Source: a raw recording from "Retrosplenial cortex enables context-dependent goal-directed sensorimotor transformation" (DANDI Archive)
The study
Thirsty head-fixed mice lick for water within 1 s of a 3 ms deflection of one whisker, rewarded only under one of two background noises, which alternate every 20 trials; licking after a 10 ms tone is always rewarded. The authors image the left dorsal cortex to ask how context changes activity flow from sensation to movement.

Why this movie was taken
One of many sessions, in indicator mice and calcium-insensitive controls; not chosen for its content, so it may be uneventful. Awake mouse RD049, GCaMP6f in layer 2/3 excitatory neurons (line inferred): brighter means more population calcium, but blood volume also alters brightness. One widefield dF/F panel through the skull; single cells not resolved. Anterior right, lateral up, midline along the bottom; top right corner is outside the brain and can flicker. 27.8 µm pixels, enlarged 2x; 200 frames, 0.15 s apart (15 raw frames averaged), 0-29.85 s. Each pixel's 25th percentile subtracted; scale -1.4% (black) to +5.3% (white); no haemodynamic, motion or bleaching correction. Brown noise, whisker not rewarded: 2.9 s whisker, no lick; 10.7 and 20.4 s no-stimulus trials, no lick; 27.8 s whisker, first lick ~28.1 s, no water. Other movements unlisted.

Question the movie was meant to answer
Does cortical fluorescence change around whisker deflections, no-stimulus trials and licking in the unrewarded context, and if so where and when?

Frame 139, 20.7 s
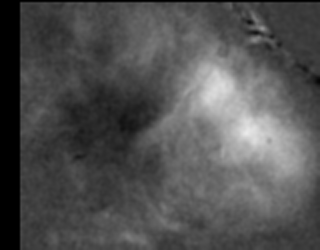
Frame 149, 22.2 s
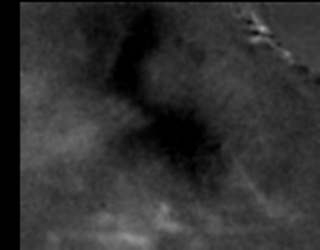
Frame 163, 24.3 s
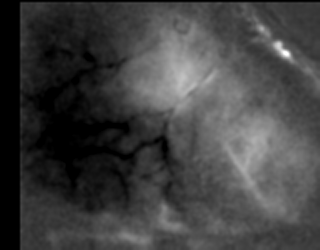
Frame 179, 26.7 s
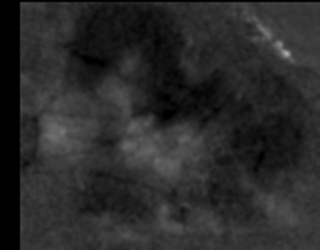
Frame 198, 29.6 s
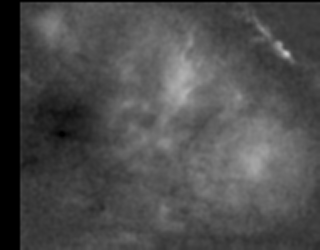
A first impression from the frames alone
After a strong limb/trunk burst, posterior vessels darken while frontal vessels are bright, and central branches later reverse from dark to bright. Seen: central cortex saturates at 22.9 s as the anterior edge flares. A posterior vessel tree is dark by 23.9 s and thickest near 24.3 s, and its central branches are bright by 25.5 s. The long frontal vessel is bright at 24.3-25.5 s, so the two vessel groups have opposite sign at the same moment. Known: dilating vessels absorb more light, and the calcium-insensitive control also shows branching dark vessels, so darkening need not come from neurons. Inference: a movement-linked vascular response may spread by region, with dilation behind and constriction or lagging inflow in front, then a fast reversal in the central branches. A reversal within about 1 s is quick for vessel diameter. A small tilt or focus shift of the brain, which can make vessel edges bright or dark, is therefore a serious rival.

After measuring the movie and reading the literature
Neighbouring brain vessels darken and brighten after a burst
In one event of one recording, a branching set of surface vessels darkened about half a second after a burst of brain activity while other vessels brightened, most likely because blood content changed differently between vessels, and none of the dark vessels measured turned bright afterwards.

What could not be tested comes first: vessel width, haemoglobin and body movement were not measurable, so dilation, constriction, vessel type and cause remain inference. In the same mouse's second session the pairing was not found.

What is seen: after a burst centred on limb and trunk cortex at 22.9 s, three of three traced posterior and central vessels darken by 0.8-1.1 % against their flanks (23.85-24.6 s), while the frontal vessel reaches +1.17 % at 25.5 s. A weaker version follows one earlier edge jerk in this clip. That makes two events in one mouse, one of them strong.

The reported dark-to-bright reversal fails. None of 15 dark structures became bright and none of three traced vessels overshot its baseline clearly; 23 of 1,968 dark pixels did, in five specks. Bright central vessels lie beside the dark ones. The dark vessels simply recover, so no one-second diameter reversal needs explaining.

Could image movement do it? The dips are nearly symmetric and peak about a second after the edge jerk, against a rigid shift. One diagonal vessel does show paired edges. A slow focus tilt is not excluded: symmetric profiles are compatible with it, and neighbouring vessels contaminate each other's flanks.

Could calcium do it? The one GFP mouse also shows bright midline-running vessels and dark branches in two of three windows, but in the third all five traced vessels are bright, and motion-like terms are sizeable. Calcium is unnecessary for such patterns; GFP does not prove the artery/vein split. An automatic detector passed in all six movies, but filter side lobes explain that and it is discarded.

Could processing do it? Averaging 15 frames blurs events by 0.15 s and cannot make a two-second sequence. Per-pixel percentile subtraction sets an arbitrary zero, so 'bright' means bright relative to that vessel's own lower values in this clip; it cannot make the time course. Dividing by a low vessel F0 can amplify added light. Black clipping (39 % of a posterior box at 24.3 s) exaggerates the thickest appearance. The chosen 30 s excerpt limits event counts.

The best explanation is blood absorption changing differently between vessels (about 80 %). The nearest opened paper, PMC11931294, reports early haemoglobin loss in large veins with arterial increase in locomotion, though its order differs. PMC6893036 reports blood gain in limb cortex with slight frontal loss. PMC12119086 documents haemodynamic signals in GFP fluorescence. The source paper, searched by keyword, does not discuss it. What remains is a caution: in this clip, uncorrected fluorescence contains vessel contrast of about 1 %, of both signs, one to two seconds late.

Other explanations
1. Slow focus change or tilt, about 12 %: predicts opposite signs by region with symmetric profiles, so symmetry does not exclude it. Against: successive time courses and opposite signs among nearby central vessels. Weakened: C2 and the trunk lie about 8 px apart, so each enters the other's flank, and high-pass side lobes exaggerate neighbour opposition. Not excluded.
2. Rigid shift, about 5 % as main cause. Against: symmetric dips and delay of about 1 s. For: a bright-dark pair on the diagonal vessel and motion speckle in RD039; local contribution likely.
3. Regional split (posterior blood gain, frontal loss) instead of artery versus vein, about 30 % as the main axis within the haemodynamic account. For: published locomotion maps (PMC6893036). Against as sole axis: both signs in central cortex.
4. Neural or additive light: calcium in tissue over or beside an unchanging, low-F0 vessel, about 8 % overall, more for the bright frontal vessel. For: bright vessels correlate with frontal tissue (r=0.46-0.49). Against: frontal tissue is bright in earlier frames without the same vessel contrast, and GFP shows bright vessels.
5. Fast reversal in one vessel, about 2 %: 0 of 15 structures, 0 of 3 traces.

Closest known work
NEAREST, PMC11931294 (opened): locomotion causes an early total-haemoglobin fall in draining and meningeal veins before an artery-led rise in barrel cortex. Same: opposite-sign vessel compartments around movement. Differs: four-wavelength reflectance, measured locomotion, and the vein fall comes first, whereas here darkening starts first and the bright frontal peak is later, which counts against a simple match.
PMC6893036 (opened): locomotion raises blood volume in limb cortex while frontal reflectance rises slightly. Same: regional opposite sign. Differs: regional averages.
PMC12119086 (opened): GFP fluorescence changes about 1 % with locomotion and correlates with vessel dilation. Differs: mainly two-photon cells.
PMC4181491 (abstract only): most dural vessels constrict during locomotion. PMC7556878 (abstract only): locomotion drives arterial dilation.
LEFT AS NEW: only that uncorrected widefield GCaMP shows this in single vessels of one event; no mechanism.

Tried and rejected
Reversal in the same vessel: rejected. Automatic line detector across six movies: all six 'passed' (held-out r -0.62 to -0.94), but 89-100 % of dark pixels lay within 20 px of bright lines, as filter side lobes and motion dipoles would give; discarded. For the same reason the GFP mask r of -0.85 and the 8.1 px neighbour distance are not used as evidence. Same-mouse template matching: best r=0.31, dark and bright masks uncorrelated; replication failed. Template correlation A versus B (0.71) includes fixed structure and shared vessels, not used. SVD with 50, 13 and 10 % components: descriptive only, neural activity contributes. Vessel width: not measurable from these files. Searches 17 and 28 found no direct report of opposite-sign vessels in widefield GCaMP, which is not proof of absence.

